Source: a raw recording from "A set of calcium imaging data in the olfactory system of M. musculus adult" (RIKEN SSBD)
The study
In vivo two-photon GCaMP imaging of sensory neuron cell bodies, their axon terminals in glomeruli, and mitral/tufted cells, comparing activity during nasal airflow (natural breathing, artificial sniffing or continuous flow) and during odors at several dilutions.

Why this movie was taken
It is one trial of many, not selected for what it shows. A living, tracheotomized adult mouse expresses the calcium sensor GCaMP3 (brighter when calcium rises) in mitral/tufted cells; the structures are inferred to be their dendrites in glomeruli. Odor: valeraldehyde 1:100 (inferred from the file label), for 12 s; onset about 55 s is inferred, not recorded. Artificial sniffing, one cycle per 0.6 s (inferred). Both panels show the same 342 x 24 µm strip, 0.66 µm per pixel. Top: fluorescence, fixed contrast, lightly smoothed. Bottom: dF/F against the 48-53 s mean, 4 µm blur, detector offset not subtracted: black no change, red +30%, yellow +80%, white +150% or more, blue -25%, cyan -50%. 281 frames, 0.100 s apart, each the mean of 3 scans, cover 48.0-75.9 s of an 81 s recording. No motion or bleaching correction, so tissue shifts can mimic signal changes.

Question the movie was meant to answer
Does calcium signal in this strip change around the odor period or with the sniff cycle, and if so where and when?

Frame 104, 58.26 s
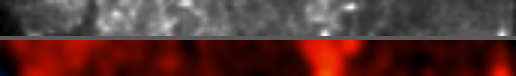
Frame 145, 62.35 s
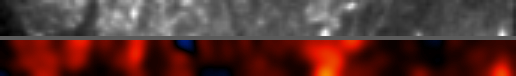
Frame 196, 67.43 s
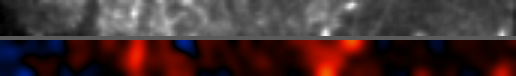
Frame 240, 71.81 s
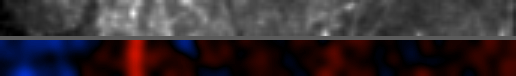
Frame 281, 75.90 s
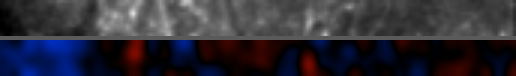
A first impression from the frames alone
One glomerulus-like region falls below its pre-odor level at odor offset and stays there for 8 s, while the stronger responder returns to baseline. Seen: the dim neuropil crosses baseline at 67.7 s and stays about 12% below it on average, near -25% in its deepest parts. Its sniff swing is about 7%, against 11% before odor. The compact cluster responded more strongly (+72% against +52%) but settles at baseline with no comparable region-wide undershoot, so the suppression does not scale with response size. Neuropil farther along sits at or slightly above baseline, which argues against laser dimming or general bleaching. The notes report a 9-15% drop in three other trials, moving with the tissue in one. Known: suppressed mitral/tufted calcium usually accompanies reduced glutamate input (PMC8059884). Inference: airflow-driven sensory input to this glomerulus stays adapted after odor, or inhibition lingers. A smaller swing on a lower base fits loss of tonic sniff drive. Depth shift and vascular change remain open, because fine lines in the bright stretch sharpen and blur late in the movie.

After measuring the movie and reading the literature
Glomerulus dips below rest after odor ends
In 4 of 4 trials of one odor in one field of one mouse, a smell-driven glomerulus-like region fell below its resting brightness within about two seconds as its odor response ended and stayed low for the eight seconds recorded, with a smaller sniff rhythm, while a more strongly activated neighbour returned to near rest; the cause was not tested.

What is missing comes first: there is no blank-air trial, calcium-insensitive marker, breathing trace or image of the sensory input. The drop can be checked; its cause cannot.

Two structures in this strip respond clearly to valeraldehyde: a dim, round, glomerulus-like region at the left edge and a compact cluster further right. Both rise and fall together but land differently. The cluster, which responds more (+61% against +45%), ends at +3%; the left region crosses baseline at 67.6 s and settles at -21% in the gray panel, -11% in the colour panel, whose offset is not subtracted. The fall takes just under two seconds and holds to the end of the file. It repeats in 4 of 4 trials (-20 to -24%), with post-odor bins below all pre-odor bins in each. All four share one field, mouse and odor, so this is one region seen four times.

Before odor, the left region swings most with each artificial sniff. Afterwards its swing is 0.54-0.66 of its former size in 4 of 4. Sniff swing also shrinks in the neighbouring bright region and the cluster, so a slightly weaker sniff is likely part of it. The left region loses more than the bright region in 4 of 4 trials, but clearly more than the cluster in only 2 of 4.

Could it be optical? Local darkening by a vessel would reduce level and swing alike; once the general swing loss is allowed for, that fits within error in all four trials. A slow darkening or focus drift could also hide under the odor response and appear at offset. Against this, tissue to the right does not dim, and in trial 21 the tissue is back in place with structure correlation 0.95 while the region is still at -16.5%. I put a neural reduction of ongoing activity at about 75%.

If neural, adapted sensory input is a good candidate: long odor reduces later glomerular responses through the periphery (PMC4585128). A glomerulus with both strong airflow drive and strong odor drive would then undershoot. The cluster (odor drive, little airflow drive) does not, and the bright region (airflow drive, weak odor response) dips only 3-9%. That is one structure of each type, and tile correlations do not separate the two factors. Lingering inhibition within the glomerulus would look the same, and no phase change persists after odor.

Post-odor suppression is a known kind of event. What I did not find in print is the pairing of a sub-baseline level with a smaller odor-free sniff rhythm while a stronger responder is spared. The likely source paper (Iwata et al. 2017) could not be read. Deciding tests: blank air, a red marker, sensory axons in the same trials, a minute of recovery, and many glomeruli ranked by airflow drive.

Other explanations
1. Lingering inhibition in the bulb or an M/T afterhyperpolarisation, about 35%. FOR: would lower level and swing; M/T post-excitatory suppression is established knowledge. AGAINST: must spare the more strongly driven cluster; inseparable without imaging input. 2. Darkening by blood-vessel change (multiplicative), about 15%. FOR: level ratio 0.77-0.80 lies inside the interval for the swing ratio relative to bright region and to cluster in 4/4 trials, so local darkening plus a slightly weaker sniff everywhere fits the amplitudes; fractional loss is similar in dim and bright pixels; dip deepens toward the dark left edge in 3/4; the adjacent gap dims too. A slow darkening during odor could be hidden under the response and exposed at offset, so the abrupt fall does not exclude it. AGAINST: must be local and spare tissue to the right. 3. Focus or lateral shift, about 10%. FOR: slow shifts up to about 1 px (2.8 px in trial 25), G1 structure correlation 0.80-0.84 after odor in the main movie, late sharpening of a dot and a line; drift during odor could likewise be masked. AGAINST: aligned values still -0.17 to -0.25 in 4/4; trial 21 at 73-76 s is back within 0.1 px with correlation 0.95 and still -0.165. 4. Bleaching or laser dimming, under 2%: the right of the strip does not dim, and F0 is similar in every trial (0.201-0.220, a check, if display contrast is shared). 5. Weaker artificial sniff after odor: likely a partial contributor (swing down in bright region and cluster in 4/4), not the whole, as the left region loses more. Rivals 1-3 may combine; percentages are judgements.

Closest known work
Nearest: PMC4585128 (opened in passages): a 30-s odor lowers later glomerular odor responses for minutes, attributed to OSN adaptation. Same: long odor leaves a glomerulus less responsive. Differs: test-odor responses, wide field, no resting level or odor-free sniff rhythm in the passages read. PMC8059884 (passages): sub-baseline M/T calcium often accompanied by less glutamate, OSN adaptation offered as one cause; analysed during odor and to 0.5 s after. PMC13116878 (passages): basal glomerular activity partly airflow-driven and glomerulus-specific; imaged 10-14 min after a 25-30 min odor. PMC7198493 (passages): mechanical responses of OSNs need cAMP; suppression for about 4.7 s after a puff in OMP knockouts, quick recovery in heterozygotes, which argues against long silencing in normal neurons after air puffs. PMC3610170 (passages): per-sniff habituation and a warning that sniff changes mimic offset responses. PMC3578271 (passages): juxtaglomerular OFF responses, a possible inhibitory source. Also opened in passages without a relevant match: PMC6397952, PMC4672005, PMC8275716, PMC7378796. Patterson et al. 2013 on odor afterimages: recalled, not opened, search limit reached. Left as new: sub-baseline level together with a shrunken odor-free sniff rhythm in one glomerulus, with a stronger responder spared.

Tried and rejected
Withdrawn on checking: (a) that swing falling more than level excludes vascular darkening; after allowing for the swing loss elsewhere the two ratios agree within error in 4/4. (b) That the abrupt step excludes drift or darkening; either could be masked during odor. (c) That dip depth follows airflow drive and not odor response; the bright region contradicts it and correlations do not separate them. (d) Sign of phase: a delayed test signal gives a negative angle, so in late odor the left region LEADS the bright region by 22-29 degrees; after odor it is within about 10 degrees of its pre-odor phase, so no lasting phase change was found to support adaptation. Pixelwise dip against odor response inside the region: inconsistent sign (0.42, -0.45, 0.41, 0.72). Swing ratios in weakly modulated tiles to the right are unstable and often above 1. First registration script failed, rerun as a check. Literature searches gave no direct match. Processing: files are one excerpt of a strip, 3-scan means, lightly smoothed, 8-bit, enlarged, with fixed contrast. Averaging and smoothing could not make a regional step, but a clipped black point changes its size, a 28-s excerpt hides recovery, and single-plane imaging leaves focus open.

